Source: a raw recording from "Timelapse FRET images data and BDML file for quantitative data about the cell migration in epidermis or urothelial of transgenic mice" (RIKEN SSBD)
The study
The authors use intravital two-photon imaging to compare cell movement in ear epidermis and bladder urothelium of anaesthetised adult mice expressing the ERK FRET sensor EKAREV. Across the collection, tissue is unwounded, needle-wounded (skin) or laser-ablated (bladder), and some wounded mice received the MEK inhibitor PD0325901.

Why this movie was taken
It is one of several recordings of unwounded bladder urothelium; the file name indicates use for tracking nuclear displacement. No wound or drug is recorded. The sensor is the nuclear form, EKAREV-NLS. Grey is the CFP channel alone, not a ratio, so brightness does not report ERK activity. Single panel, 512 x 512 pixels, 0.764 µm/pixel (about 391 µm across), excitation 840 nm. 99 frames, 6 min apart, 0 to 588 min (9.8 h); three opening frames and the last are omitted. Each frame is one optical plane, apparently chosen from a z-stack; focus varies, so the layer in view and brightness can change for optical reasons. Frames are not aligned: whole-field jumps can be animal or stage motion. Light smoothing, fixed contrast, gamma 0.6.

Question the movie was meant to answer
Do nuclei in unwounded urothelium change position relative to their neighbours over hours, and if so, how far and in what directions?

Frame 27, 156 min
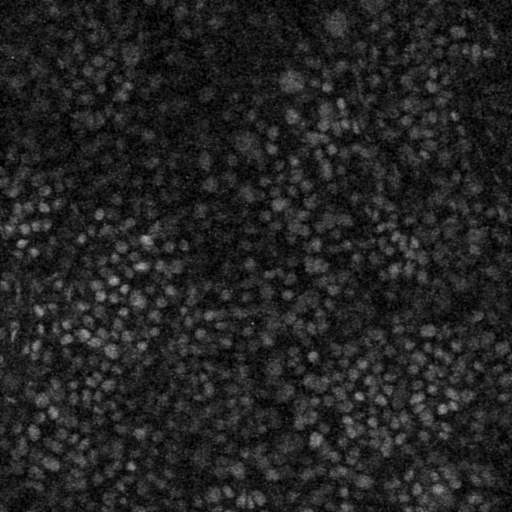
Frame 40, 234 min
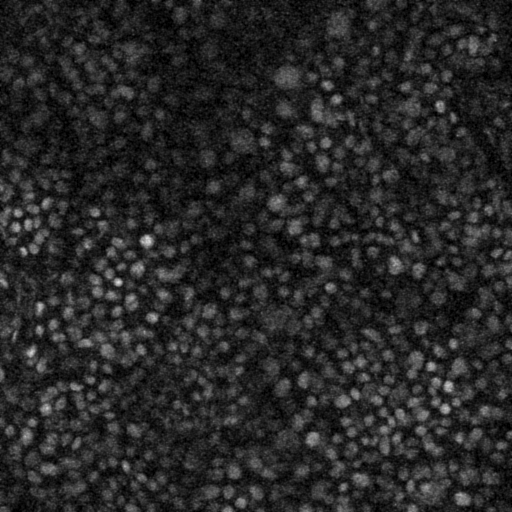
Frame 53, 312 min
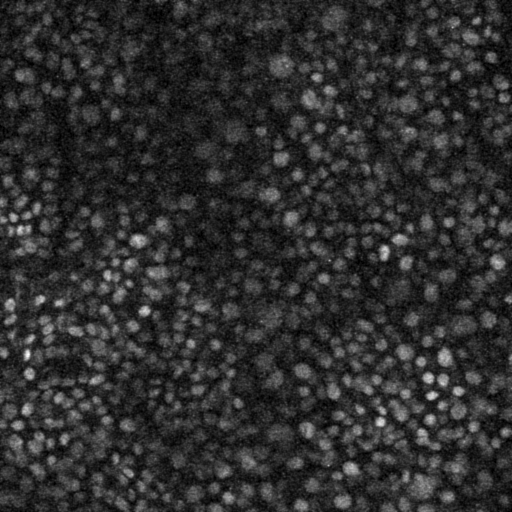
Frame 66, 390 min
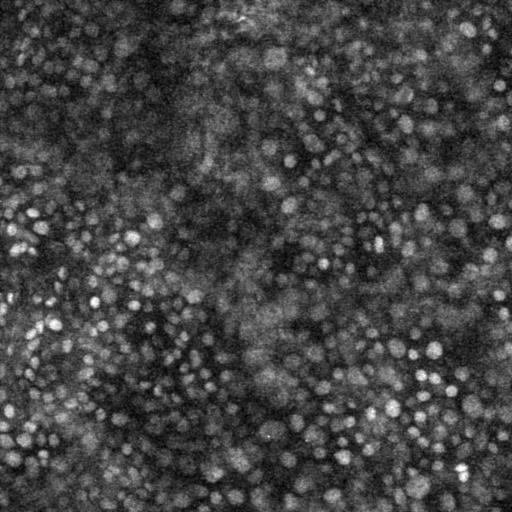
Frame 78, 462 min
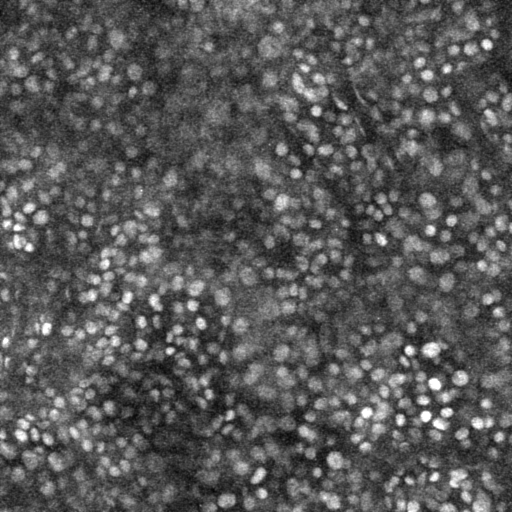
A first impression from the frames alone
The epithelium drifts about 45 µm while the stromal landmarks and fold pattern beneath it stay put. Seen: one large, probably umbrella-cell or intermediate nucleus travels about 45 µm in one overall direction between 156 and 588 min. Large nuclei in the lower-right patch travel about 20 µm or more the same way. Thin profiles along the upper-right dark track at 0 min reappear from about 432 min in nearly the same place. The nest at the lower-right margin, with its dark curved border, is present at 12-48 min and again at 432-588 min in nearly the same place. The patches also keep their sites while nuclei within them drift. Inference: cells may be carried across a nearly fixed relief of folds and vessels, a slow slip of unwounded urothelium over its lamina propria, or of upper layers over basal ones. Stage drift alone should carry stroma and epithelium equally. Tilt, unequal depth, or different stromal profiles seen early and late could imitate this.

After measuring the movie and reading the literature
Bladder lining glides over its nearly still bed
In an unwounded mouse bladder held under an imaging window, the cell lining crept several micrometres per hour relative to slender nuclei and folds beneath it, a gliding behaviour that the authors' own figure files and later papers already point to.

What cannot be tested comes first. The cause of the motion, the exact slip plane and the identity of each thin profile need full stacks, collagen or vessel labels and an inhibitor; the deposit has none. The landmark claim over ten hours is only probable: the upper-right pair, if it is one structure, moved about 15 µm upward.

What is seen is directional tissue motion. One large nucleus is followed for 43 µm between 156 and 588 min, and about 200 nuclei per window drift up and left at 4.6-6.7 µm/h with order 0.76-0.86. The flow is uneven and partly reverses at the lower right.

The decisive comparison is within the same frames. At three hand-picked stromal sites, nuclei differ from the thin profile by 9-12 µm in 1.6-2 h. An independent automatic check gives smaller values at the upper-right and right-margin profiles, 5.5-8.1 µm, and finds 17 of 23 ridges slipping over 5 µm against local nuclei; six do not, and the set includes unidentified ridges. In one shorter window the slip at the upper-right pair is only 3.8 µm. The relief of folds shifts about 2 µm over seven hours. Stage drift cannot make two tissues move differently in one frame. Choosing one plane per time point could change which layer is seen, and is not fully excluded here, but cannot easily carry single nuclei several diameters.

Figure1H, filmed at the urothelium/lamina propria boundary, is much clearer. With an adequate search range, 75-135 round nuclei per run (135 of 155, 96 of 123, 75 of 106) exceed 10 µm/h, at 31-37 µm/h on the urothelial side; thin nuclei run at about 3-5.5 µm/h, with 5 of 12, 1 of 20 and 3 of 24 above 10. The pictures show the slender nuclei in place. Figure1EF is weak and the cytoplasmic movie untestable. So the strong claim rests on one movie of three, plus a moderate case here.

Small and large nuclei move alike, so slip between epithelial layers is unsupported; slip at the base is inferred.

Novelty is low. The authors filmed this boundary for a figure; their probable paper is titled for gliding urothelial migration but was not read. The lab review reports no significant basal/umbrella difference, and the nearest opened paper, PMC12508895, uses stationary endothelial nuclei to show gliding. Only a tension remains: its vehicle controls did not migrate in 2 h, while these two untreated recordings do. Suction, pressure and exteriorisation may explain that.

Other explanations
1. Stage or animal drift (under 5% as whole explanation): would move both tissues alike; it does not. It probably contributes early, when the stromal pair also moved up.
2. Focus change, tilt, or the authors' choice of one plane per time from a z-stack (about 10%): brightness and layer do change. Against: nuclei were followed frame by frame over several diameters, stroma in the same frames shifts differently, Figure1H landmarks stay sharp. Needs the full stacks, not available.
3. Upper layers over basal layers (about 10%): displacement does not depend on nuclear size, but size is a weak proxy for layer and only 7-22 nuclei per window are large.
4. Passive creep under suction and pressure (about 30% as cause): preparation described in checks. Not testable here.
5. Early and late thin profiles are different structures (about 30%): damages only the ten-hour landmark claim.

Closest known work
Nearest opened: PMC12508895 (read in part), same lab and sensor: urothelium glides over stationary endothelial nuclei and collagen at about 40 µm/h after immunogenic stimuli, FAK/Src dependent. Same: the landmark logic and the sheet-like slip. Differs: triggered, and vehicle controls did not migrate collectively in 2 h. PMC6387119 (read in part): summary of Sano 2018. PMC5112504 (read in part): preparation and cell identification. PMC5061546 (abstract only): basement-membrane sliding in C. elegans. Sano 2018: not opened. Left as new: at most, speeds in two unwounded recordings that sit awkwardly with the 2025 stationary controls.

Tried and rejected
First correlation script failed; first tracker returned nothing; both rewritten. Direct long-gap nuclear matching is unreliable (ncc about 0.1). Lower-right stromal match at frame 78 is ambiguous (0.35) and was not used. First Figure1H tracking hit its search limit in 67 of 104 and 45 of 82 nuclei; repeated with a wider search, none at limit, same speed. Larger templates admit more moving 'thin' objects there (5 of 12 in the first run), probably by capturing neighbouring urothelial nuclei. Thin/round sorting in Figure1EF is contaminated. Inter-layer slip by size: none found.

